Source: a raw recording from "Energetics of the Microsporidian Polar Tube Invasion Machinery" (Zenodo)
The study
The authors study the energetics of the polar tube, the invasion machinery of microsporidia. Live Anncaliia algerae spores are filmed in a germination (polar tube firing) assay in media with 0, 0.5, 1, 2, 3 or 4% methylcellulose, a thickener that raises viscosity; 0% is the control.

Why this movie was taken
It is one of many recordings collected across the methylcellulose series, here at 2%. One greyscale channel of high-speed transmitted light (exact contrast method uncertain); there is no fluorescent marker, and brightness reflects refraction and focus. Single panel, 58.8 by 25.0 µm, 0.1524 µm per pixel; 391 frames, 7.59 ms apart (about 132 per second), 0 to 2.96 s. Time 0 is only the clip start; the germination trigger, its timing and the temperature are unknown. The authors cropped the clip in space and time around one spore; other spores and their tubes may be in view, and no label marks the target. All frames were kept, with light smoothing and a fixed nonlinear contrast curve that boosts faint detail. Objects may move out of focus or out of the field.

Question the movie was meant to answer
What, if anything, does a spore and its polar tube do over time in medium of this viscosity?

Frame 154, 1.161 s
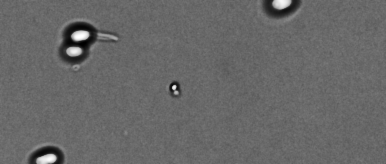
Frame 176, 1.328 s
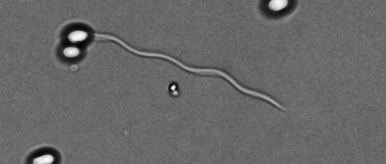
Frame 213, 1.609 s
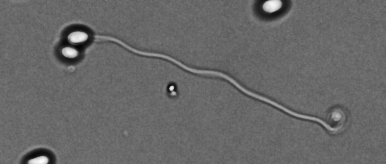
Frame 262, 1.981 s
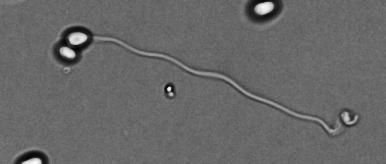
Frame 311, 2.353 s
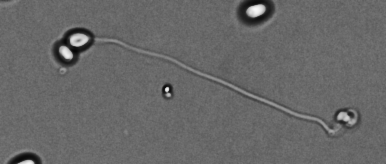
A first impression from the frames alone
Slow features inside the shaft are too slow to be the cargo that burst out: entry during the surge, or a sudden flow, is needed. Frames, from the notes: features seen from about 1.45 s slide tipward at 30-35 µm/s, and the body bursts out at 2.133-2.140 s. Inference: a feature starting near the spore at 1.45 s would cover only about 24 µm of the more than 41 µm path by then. The ejected material therefore probably entered earlier, during the fast phase, or flow jumped at ejection. The fade reaching the spore-side half about 15 ms before the middle suggests such a jump. This looks like a loaded, closed tube that abruptly opens, not a steady delivery line.

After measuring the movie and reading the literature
Tube contents slow, then a body suddenly appears
In one filmed spore, features inside the fired tube slowed and none was seen to reach the far end before a cell-like body suddenly appeared there and the tube faded, which fits the pause-then-burst cargo movement that the source paper already describes.

When an Anncaliia spore fires, a tube shoots out and the infectious cell must follow through it. The first reader proposed that features sliding inside the finished shaft are too slow to be what bursts out, so cargo must have entered earlier or flow must jump. These data cannot say what the features are, whether the tip was closed, or which alternative holds: there is no dye and no feature was followed through the burst.

What is seen: in the one movie where the claim can be tested (1 of 6), 0 of 5 tracked features reach the end of the 38.7 µm shaft before a body appears between 2.133 and 2.140 s. The lead dark feature slows from about 115 to 16 µm/s, not a steady 30-35. One measurement goes against smooth slowing: the lead bright track appears to speed up at 1.57-1.63 s, then stalls at 30 µm, possibly a tracking switch. A second 2% spore shows similar slowing, but its late tracks are barely above null and no burst was measured there.

The fade is more complex than described. The part 6-15 µm from the spore side does lead the middle by about 11 ms, but the tip side fades earliest, and the 5 µm nearest the spore fades last. Onset times are not in simple order. So the fade does not demonstrate a flow jump from the spore. The stage did not refocus, since debris and a neighbour are flat, but the shaft straightens and the spore shifts at the same moment. The 0% clip fades with its body, the middle later by about one frame; the 1% clip fades spore to tip. The firing spore darkens faster just after the burst, which is only suggestive.

Best reading, inferred: filling during the surge, slow creep, then abrupt release. The features could instead be inner tube still everting, since the coil lengthens by eye until the burst.

This is largely known. The source paper states that the nucleus pauses mid-tube and is abruptly expelled, enters only after half the tube is out, and needs a further drive such as spore buckling. The 2020 study saw the pause in all seven movies and the waves shrinking as cargo emerges. Narrower empty tubes are reported in another species. What is left is label-free feature speeds and an irregular fade order in one clip, which shaft motion could partly produce. A nuclear dye with fast imaging would test it.

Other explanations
(a) The features are the inner, not-yet-everted tube sliding while the coiled tip still everts, not cargo (about 35%, compatible with two-stage delivery). For: they slow as extension slows; the coil grows by eye. Against: several features enter at different times and one moves after ejection. Untested.
(b) Tube narrowing and straightening on pressure release cause most of the fade, not a passing cargo boundary (about 55%). For: the fade order is not one-way, straightening coincides, empty tubes are narrower in another species. Untested directly.
(c) Whole-stage focus change (<5%): debris and neighbour are flat and timing is staggered. Local out-of-plane motion as a substantial contributor: ~25%, especially near the 19 µm bend and near the shifting spore.
(d) Steady delivery of the body by the observed creep (~10%): measured speeds fall short, but the features may not mark the cargo.
(e) Tracking artefact making the features (<5% for the lead dark and fourth tracks, which greatly exceed nulls; about 30% for the late lead bright track).

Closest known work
Nearest: PMC10942582 (opened in passages, source). Same species, same pause then abrupt expulsion, same argument for a second drive. Differs: re-analysed dyed nuclei, not transmitted-light features. Left as new: only the label-free feature speeds and the position-resolved fade in one clip.
PMC7526891 (opened in passages): A. algerae nuclei enter before full extension, travel at about 270 µm/s and pause in all seven movies; wave amplitude falls as cargo emerges (credited there to its reference 24, Frixione et al. 1992, not opened).
PMC10931468 (opened in passages): Vairimorpha necatrix cryo-ET; cargo-filled tubes >120 nm with thin wall, empty tubes narrower with thick wall; a possible basis for the fade; static snapshots, different species.
PMC10865828, PMC10381864, PMC10229552: seen in search only, not opened.

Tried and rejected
Unguided per-frame minimum tracking locked onto a fixed mark at 2.3 µm; replaced by guided tracks with shifted nulls. Guided tracks depend on a hand-placed corridor, so they are less independent than an unguided search. The unguided search in 2% spore 7 locked onto a tube-end artefact and its reversed null scored as high; guided tracks replaced it. Spore brightness first fell on the neighbouring spore; redone on the firing spore. The 0% fade was unreliable in the first kymograph, so strips were used: mid strips where contrast inverts failed or disagreed (x 290: 128.35±0.36; x 330: no fit). Part of a check failed; its 1% fade was rerun in a check, the 0% spore-centre measure was not. A volume budget was dropped because refraction exaggerates size and the body may swell. Distinguishing cargo from inner tube, and a dye test, cannot be run on these data.
Excerpting and processing: these are single-plane frames with no projection. Path tracing used a three-frame average, but intensities came from single frames. The frame interval (7.59 ms) limits the 11 ms lag to ~1.5 frames. The fixed nonlinear contrast curve distorts fade size more than timing. Straightening of the moving shaft could contribute to fade order, but is unlikely to create the long sloping lead track.

